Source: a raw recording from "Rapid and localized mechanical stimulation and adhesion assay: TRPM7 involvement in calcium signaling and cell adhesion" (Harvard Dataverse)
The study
The authors vibrate the soft gel beside cultured human umbilical vein endothelial cells (HUVECs) with a glass probe and record intracellular calcium, testing gel coating in one series and the ion channel TRPM7 in another.

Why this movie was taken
It is one of many single-field recordings, collected to compare cells given TRPM7 siRNA with cells given non-targeting siRNA; it was not chosen as an example. This dish received TRPM7 siRNA two days earlier; knockdown in this cell was not measured. Gel: fibronectin-coated polyacrylamide, about 20 kPa, 37 C. Left: DIC. Right: same field, YPet/ECFP ratio of the Cameleon calcium sensor (higher = more calcium), log colours: blue <=1.5, cyan 2.0, green 2.7, yellow 3.7, red >=5. Brightness follows sensor fluorescence; colour in dim areas is unreliable. Widefield 40x, about 0.4 µm per pixel (inferred). 41 frames, 0-683 s, unevenly spaced: every 30 s to 120 s, a gap to 219 s, 4 s then 10 s steps to 503 s, then every 30 s. The stimulus falls in the 120-219 s gap (between frames 5 and 6): the probe is set about 6 µm from the cell edge, vibrated briefly (about 207 Hz) and lifted. Vibration is not filmed and probe position is not logged. Fluorescence is smoothed and background-subtracted, with no bleach or drift correction.

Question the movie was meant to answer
Does the calcium ratio in a TRPM7-siRNA cell differ before and after the vibration, and if so when, where and for how long?

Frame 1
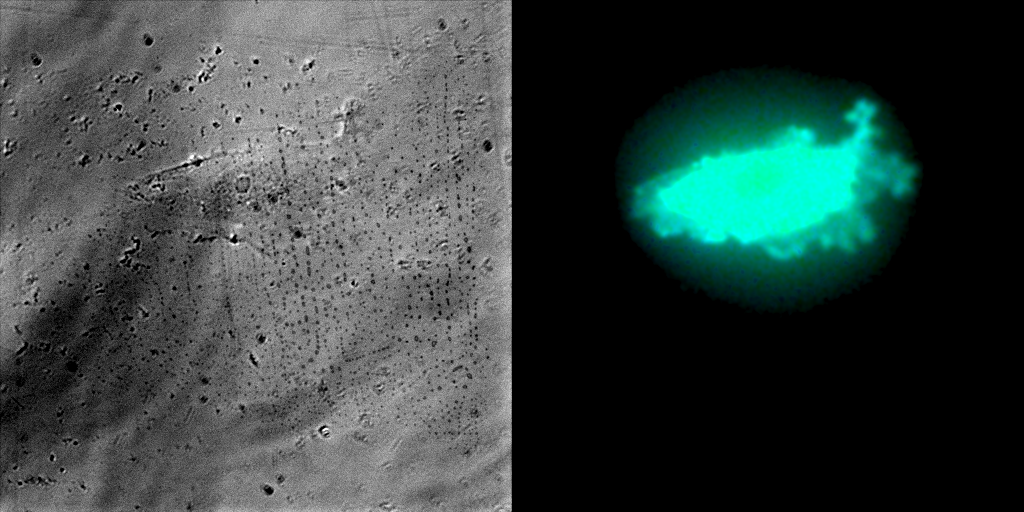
A single sensor-expressing human umbilical vein endothelial cell is spread on a soft, fibronectin-coated gel, to which it would normally be linked through integrins, focal adhesions and contractile actin. Through these links gel movement can load the cortex and membrane. In endothelial cells generally, such load can admit calcium through stretch-sensitive channels or release it from the ER via IP3 receptors, before SERCA and plasma-membrane pumps restore the low resting level. TRPM7, a calcium- and magnesium-permeable channel fused to a kinase, is one candidate entry route. The siRNA should reduce it, but how far it did so here is unknown. When calcium binds Cameleon's calmodulin, energy transfer from ECFP to YPet rises, so the ratio reports calcium.

The cell now appears to be at rest: the ratio is fairly even across the body, a little above 2, with no local hot spot or wave front. The slightly higher central ratio may reflect the thicker perinuclear or nuclear region rather than a calcium signal. The cell is elongated, with lobed margins and branched processes at one end, suggesting uneven adhesion or partial retraction; parts of its low-contrast border show in DIC. The dim surrounding halo is probably out-of-focus light, not cytoplasm. One frame cannot establish a stable baseline; the next four, also before vibration, will test it.

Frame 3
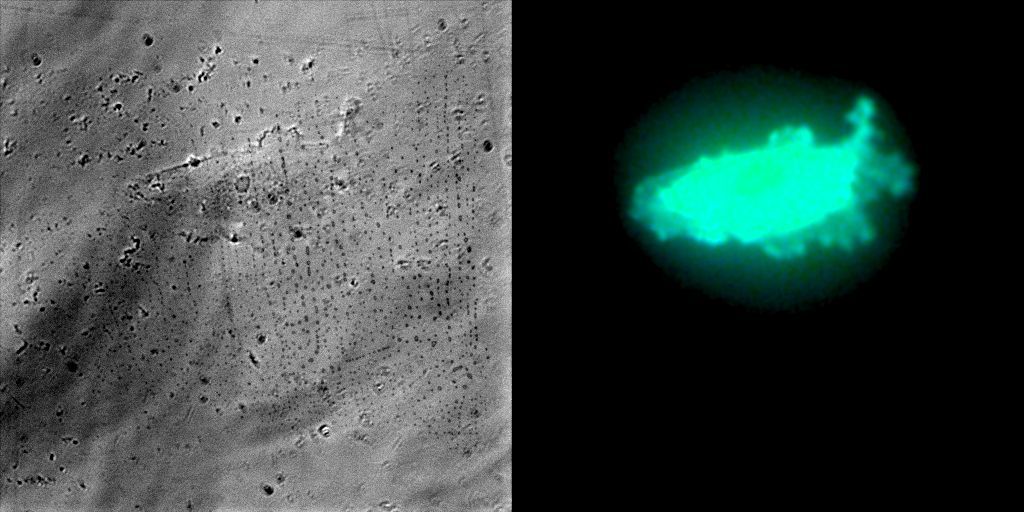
The cell holds its resting calcium steady while its edge keeps remodelling. Across three pre-vibration frames the ratio stays a little above 2 throughout the body, with no spike or travelling wave. This suggests that calcium leak and entry are balanced by SERCA and plasma-membrane pumps, although sampling this sparse could miss brief transients. By the stated 30 s cadence these frames span about 60 s, rather than the labelled 34 s.

The small lobe midway along the upper margin broadens, and its border becomes more distinct in DIC, while the blunt end opposite the branched processes also becomes more lobed. These are probably local ruffles or small lamellipodia driven by branched actin assembly, though a slight lift of the edge could look similar. They change with no visible calcium rise, so later edge movement alone will not be evidence of a response to vibration. The slightly higher central ratio also persists, as expected of a standing regional difference rather than a transient.

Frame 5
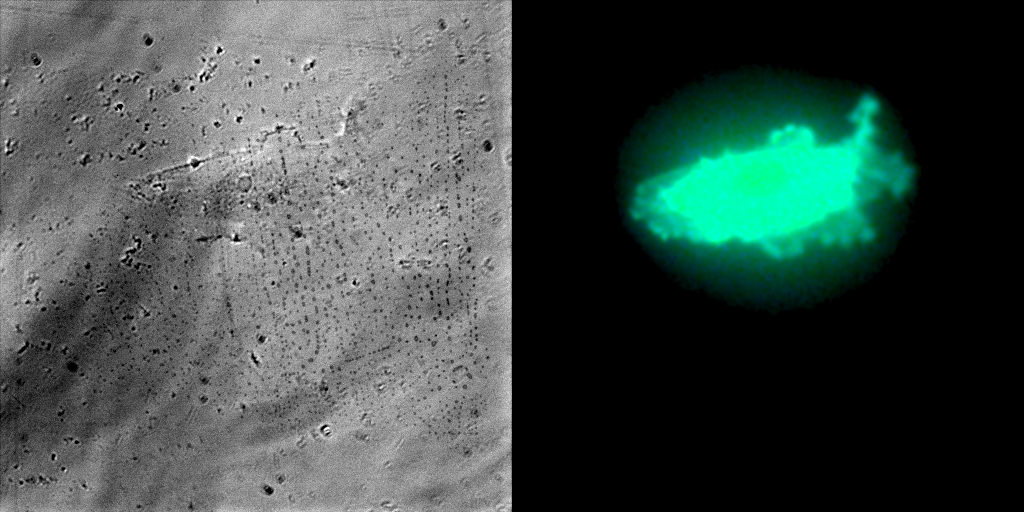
The cell reaches its last frame before vibration with calcium close to rest and no spike, hot spot or wave. The ratio does edge slightly upward over these three frames, fairly evenly across the body, so the baseline is better called nearly steady than flat. A slow gain of calcium entry over pumping could do this, but so could ECFP bleaching faster than YPet or a change in background, since no drift correction was applied. A later rise will have to be faster, larger or more local than this creep to count as a response. By the stated cadence this frame falls near 120 s.

The edge keeps remodelling. The lobe on the upper margin becomes a smoother arch with a brighter rim, and the blunt end looks more beaded. The rim is probably a ruffle folding upward and thickening locally, and no local ratio change accompanies it. The branched processes hold their positions, which suggests they remain attached to fibronectin.

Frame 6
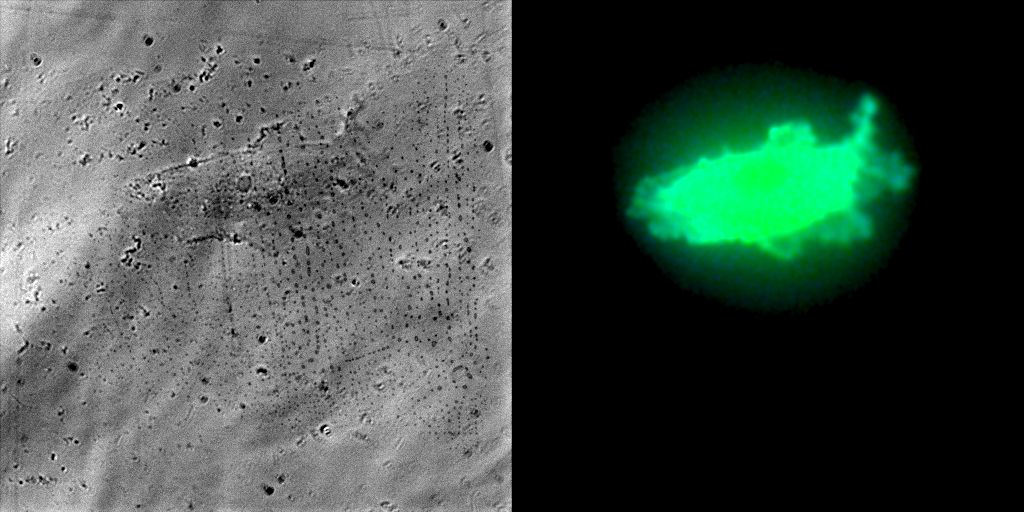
The cell's calcium ratio is modestly but clearly higher after the vibration. By the stated schedule this is the first post-stimulus frame, at 219 s. The body has gone from 2.20 to about 2.36 and the probable nucleus from 2.27 to about 2.47. The gain is graded: about 0.2 in the central part of the cell, 0.12 to 0.15 toward the two ends and about 0.1 in the thin processes, with no sharp hot spot or wave front. Gel strain could have opened calcium entry through remaining TRPM7 or other channels, or triggered IP3-dependent release from the ER, leaving a partly cleared signal. The pre-vibration creep, simply continued over these 99 s, would give about 0.07, so drift could supply nearly half of the rise but not all of it. Bleaching during a single exposure is unlikely to supply the rest, because each earlier exposure added only about 0.02. The onset and any early peak were missed.

The cell remains spread, with its branched processes in place, so the stimulus caused no obvious detachment. The upper lobe fills out and its DIC border becomes kinked, while the lower margin redraws. This is probably continued ruffling, which was already under way before vibration.

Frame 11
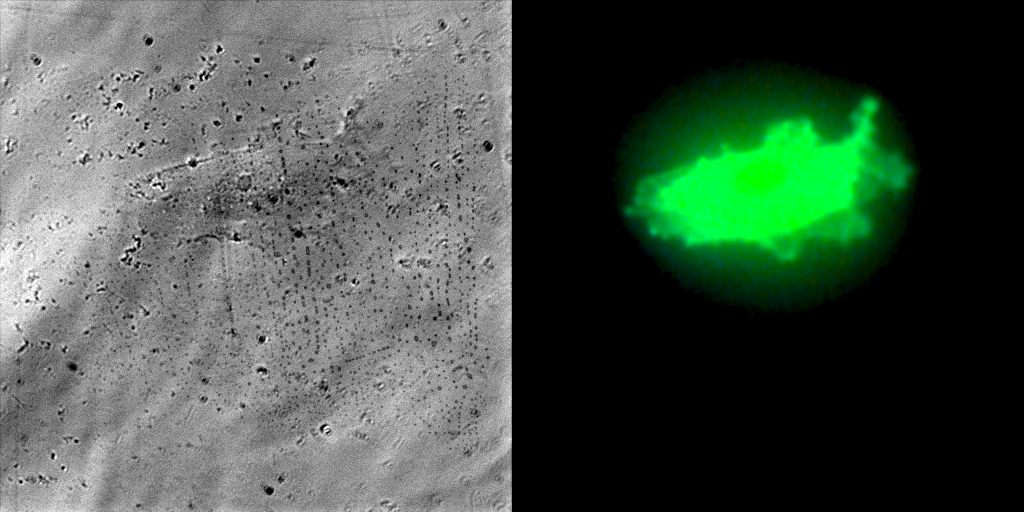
The cell's calcium ratio keeps rising instead of recovering, from about 2.36 to 2.56 over 44 s by the stated schedule, which puts this frame at 263 s. The climb is fastest at once, nearly 0.01 per second over the first 4 s step, and then slows. It runs smoothly through the body and processes, and the blunt end, which had lagged, gains slightly more than the middle, so the early unevenness shrinks. The oval central region, probably the nucleus, stays highest at about 2.70. With no front, hot spot or decline, pumps clearing a release peak missed in the gap does not fit. Sustained entry through store-operated or mechanosensitive channels, outpacing SERCA and plasma-membrane pumps, could raise calcium this way. ECFP bleaching fits less well: the rise is several times faster per second than before vibration and about twice as large per exposure, whereas steady bleaching should not speed up after a pause.

The upper lobe's kinked DIC border fades and the lower margin smooths into an arc, probably ruffles flattening, while the branched processes stay in place apart from a slight drawing-in of the spike's tip.

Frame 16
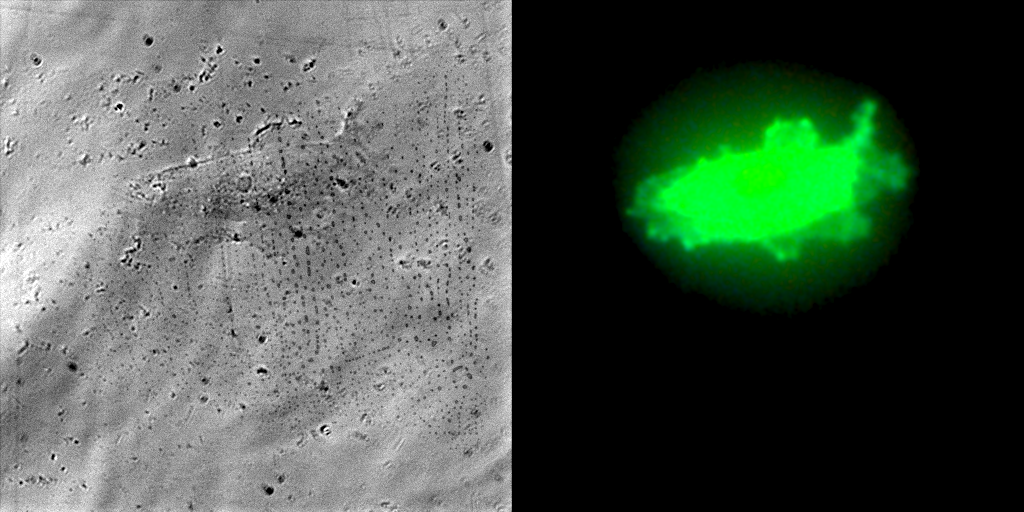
The cell's calcium ratio creeps up by only about 0.05 over 50 s, to 313 s by the stated schedule, with no sign of recovery. Most of the body reaches about 2.6, while the probable nucleus reaches about 2.75. The climb is roughly a quarter as fast as over the previous interval and still has no front or local source. Entry and pumping could be approaching a new balance. Exposures are evenly spaced through both stretches, so bleaching by a fixed amount per exposure would not slow like this, although a settling background error could. Neither this shape nor its timing identifies a role for TRPM7.

The edge is more active than the calcium signal. The upper lobe rounds up with a bright, scalloped rim, and its kinked DIC border returns as a thick, irregular line, while the arc at the lower margin breaks up. This probably reflects repeated ruffling, as actin assembly folds the membrane upward in one place and flattens elsewhere. The spike at the branched end starts to withdraw: its tip moves inward by about 1 µm and thins while its base stays put, so its outermost adhesions are probably releasing. The outer process beside it barely moves.

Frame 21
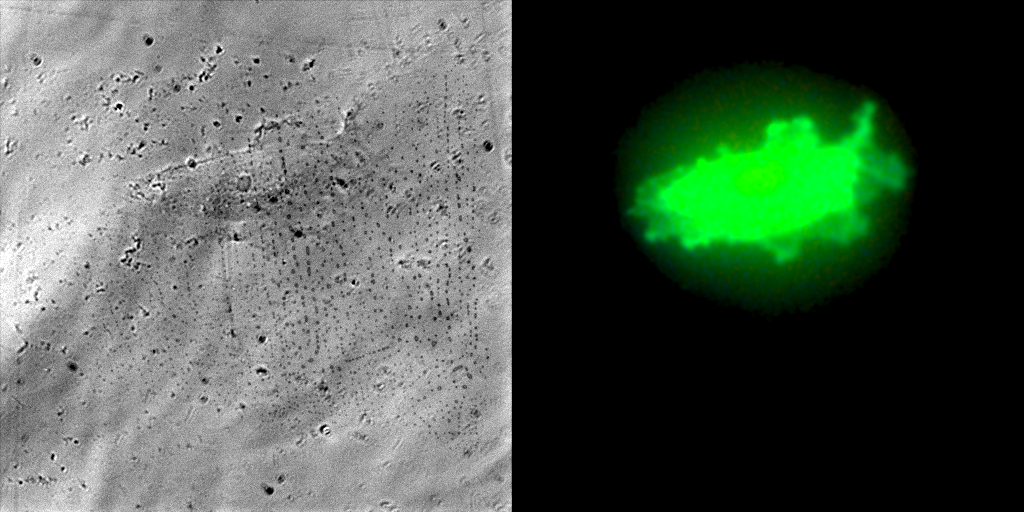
The cell's calcium ratio has nearly levelled off. Over 50 s, to 363 s by the stated schedule, most of the body gains only about 0.03 to reach 2.64, and the probable nucleus reaches about 2.78. No spike, wave or local source appears. If calcium really rose, entry and leak are now close to balanced by SERCA and plasma-membrane pumps at a higher level, since nothing is being cleared back toward baseline. The slowing weakens a steady linear drift as the whole explanation, although a slow calcium fall offset by upward drift could also look like a plateau. The timing fits a rise that began in the vibration gap, but a causal link remains unproven.

The upper lobe loses its full, rounded outline: its rim becomes notched and its thick DIC border breaks into fainter pieces. Ruffles there are probably collapsing or thinning as actin turns over, without a matching local calcium change. At the branched end the spike goes on withdrawing, its tip moving in by nearly another micrometre as its side branch is absorbed, while the outer process stays almost in place.

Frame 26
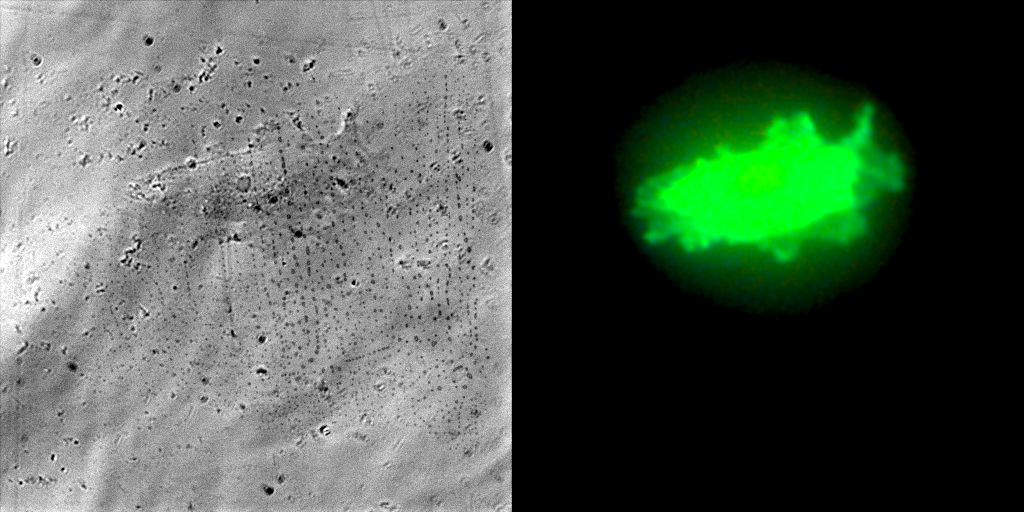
The cell holds its calcium ratio on a plateau. Over 50 s, to 413 s by the stated schedule, most of the body stays near 2.64 and the probable nucleus near 2.78, with differences no larger than the flicker between neighbouring frames. If calcium is really raised, entry and leak are matched by SERCA and plasma-membrane pumps, with no spike, wave or clearance toward rest. With exposures evenly spaced, the continued flatness further weakens steady bleaching as the cause of the earlier climb. Slow calcium recovery hidden by upward drift remains possible, so the plateau does not tie the rise to vibration or TRPM7.

The upper lobe goes on reshaping: its shoulder nearer the blunt end draws back, leaving a sloping peak toward the branched processes, while its DIC border thins to fragments. Actin is probably disassembling on one side while the other side pushes a little further out, without a matching calcium change. The neighbouring spike continues to thin and shorten by about 1 µm, so the cell is losing ground there with calcium flat; the outer process is nearly still.

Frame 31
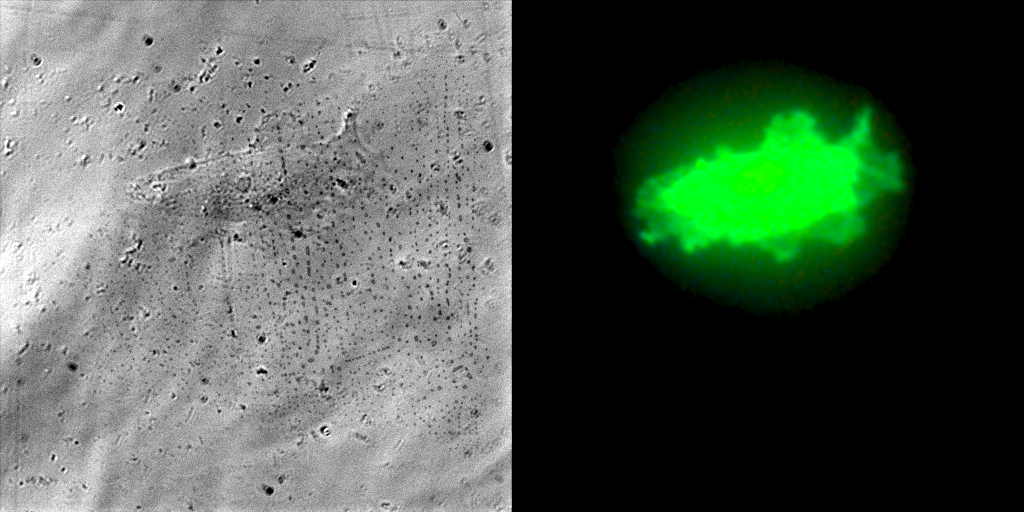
The cell still holds its calcium ratio on the plateau, now about 100 s long and reaching 463 s by the stated schedule. Most of the body stays near 2.65 and the probable nucleus near 2.78, with small shifts that come and go between neighbouring frames. Any raised calcium would need entry and leak to keep matching SERCA and plasma-membrane pumping, with no net clearance. That argues against one brief release being cleared over this period, but a settled sensor offset would look the same, so a response to vibration remains unproven.

The upper lobe re-extends on the side that had drawn back: its sloping peak becomes a blunter, broader crown, and its DIC border becomes more continuous. Actin assembly has probably resumed there, so the earlier withdrawal was part of a ruffling cycle rather than lasting retraction. At the blunt end, the thin margin beside the small lower projection draws back and leaves it as a knob. The spike at the branched end retracts faster, by roughly 1.5 µm, and a smooth concave edge now links its base to the outer process. Actomyosin tension between the remaining attachments would draw the margin into such an arc. None of these changes has a matching calcium signal.

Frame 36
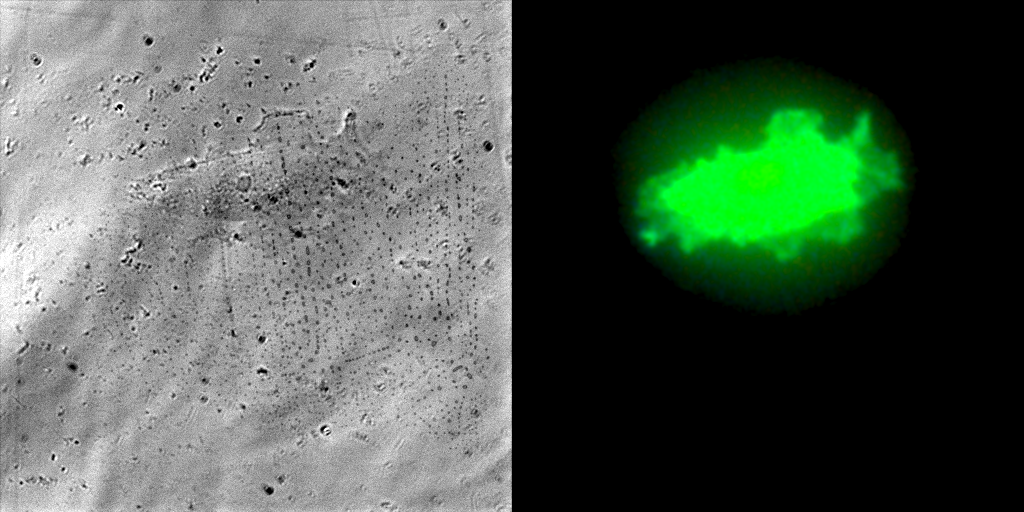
The cell's calcium ratio stays on its plateau, now about 170 s long and reaching 533 s by the stated schedule. Most of the body is still near 2.64 and the probable nucleus near 2.77, with no wave, local source or sustained return toward rest. If calcium is raised, entry and leak still balance SERCA and plasma-membrane pumping; a settled sensor offset remains equally possible. The last step is 30 s rather than 10 s, so exposures are becoming sparser, but one such step cannot separate bleaching from calcium.

The upper lobe narrows to a more rounded peak, then broadens into a flat-topped crown late in the interval, while its broken DIC border becomes a thick, nearly straight line. Branched actin is probably pushing this margin out again and folding it upward, continuing the ruffling cycle without a matching calcium change. The spike withdraws by about another micrometre toward its persistent base, while the outer process barely moves, so adhesion still differs between these neighbours. The knob at the blunt end persists.

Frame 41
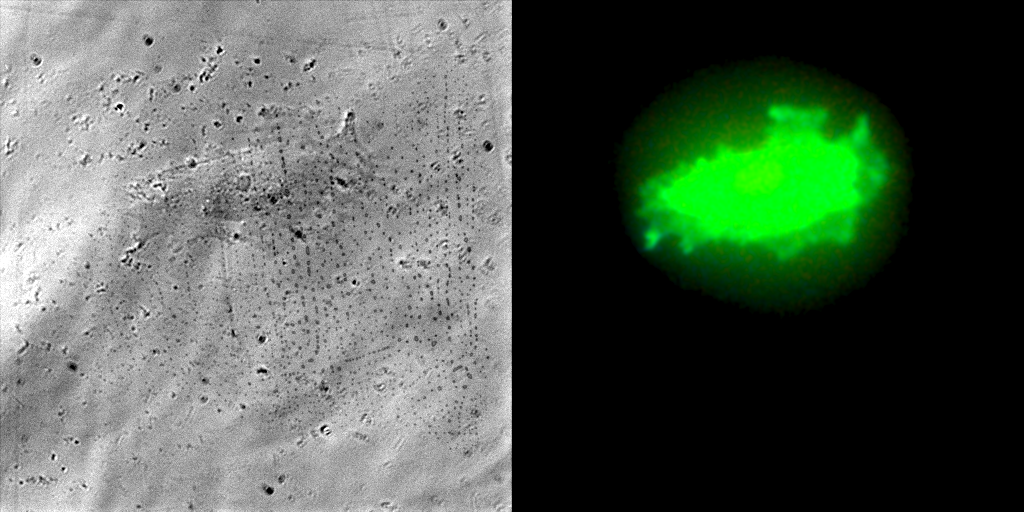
The cell ends the recording without restoring its initial calcium ratio. It stays near 2.64 until 623 s, then rises slightly but clearly in the last two frames, to about 2.70 in the body and 2.85 in the probable nucleus at 683 s. The step exceeds the plateau's flicker and occurs across the whole cell, with no wave or focal source. If real, entry or leak again exceeds pumping. Earlier dense imaging gave a plateau, so bleaching in proportion to exposures explains this late rise poorly; a background or focus shift remains possible. The ratio is higher after vibration, broadly across the cell and through the end, but its cause remains unresolved, as does TRPM7's role.

The outer branched process now shortens by about 4 µm and its tip rounds, while the neighbouring spike, already reduced to a short stub, slows almost to a stop. Weakened adhesion under actomyosin tension is probable. The upper lobe moves out further and develops an overhanging corner toward the blunt end as its DIC border fades to fragments, probably by uneven protrusion and ruffle flattening.

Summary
The endothelial cell holds calcium at rest by balancing leak and entry against SERCA and plasma-membrane pumps, while integrins and actin link it to the gel. Gel strain could upset this balance: in other HUVECs vibrated this way, calcium entry through stretch-activated channels followed by IP3-dependent ER release gives mostly cell-wide rises [PMC3203865]. Here the Cameleon ratio crept from 2.12 to 2.20 over 0-120 s. It was about 2.36 at 219 s, the first post-vibration frame, climbed quickly to 2.56 by 263 s, then slowed and levelled off near 2.65 by about 343-363 s. It stayed there to 623 s and stepped up to 2.70 by 683 s, with the probable nucleus higher throughout. No spike, wave or focal source appeared, and the ratio did not return to baseline.

Meanwhile the upper lobe ruffled in cycles but grew outward overall, by about 7 µm, probably by actin assembly that began before vibration. The spike at the branched end withdrew by a similar distance, mostly between about 263 and 533 s, and the outer process beside it followed late, probably as adhesions released.

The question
The movie answers partly. The ratio does differ: 2.12-2.20 in the five pre-vibration frames (labels 0-68 s), about 2.36 in the first afterwards (label 85 s, schedule 219 s), and near 2.65 from about 343-363 s on. The increase is cell-wide, at first larger in the centre than at the ends, and lasts at least 464 s after imaging resumes.

The 99 s gap hides the onset and any early peak. The climb slows with a time constant of about 40 s, and running that curve back reaches baseline near 200-205 s, late in the gap. This fits a start around the vibration but assumes the same curve held unseen. Drift is a real rival: a second TRPM7-siRNA cell from this dish crept up about as much before its vibration and went on rising to the end. It did not show the fast climb seen here just after imaging resumed, and continued linear creep covers less than half of this cell's gap rise. Steps that grow after vibration and then vanish at equal exposure spacing also argue against bleaching alone. So a response is plausible but not proven, and its sustained level may include drift. It is unlike a non-targeting cell recorded in January, which went from about 2.4 to 3.2 and had nearly recovered within some 70 s of imaging, while a non-targeting cell from the same day stayed near 1.9. These few cells, without measured knockdown, cannot show TRPM7's role.

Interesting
1. The upper lobe ruffles in cycles, before and after vibration, while advancing overall and without matching local calcium changes. This suggests a persistent site of Rac- and Arp2/3-driven actin assembly. I am fairly sure of the reshaping but not of the mechanism. Imaging F-actin with a membrane-targeted calcium sensor, with and without Arp2/3 inhibition, would test it.

2. The spike at the branched end holds its length before vibration, begins to withdraw as the calcium rise slows, and is a stub by about 533 s; the outer process then shortens by about 4 µm. Adhesions there seem to fail in sequence. The order is clear; a link to calcium, vibration or TRPM7 is speculative. Paxillin imaging with traction microscopy, in unvibrated and control-siRNA cells, would test it.

3. The probable nucleus reads highest, and its lead over the body doubles, from about 0.07 to 0.14, after vibration; the thin processes and the blunt-end knob match the body before and read lower afterwards. This could reflect a real calcium gradient, different sensor behaviour or background subtraction in thin regions. I am confident of the central pattern but unsure of its cause, and the dim edges are least reliable. A nuclear dye, confocal imaging and ionomycin/EGTA calibration of each region would separate these.

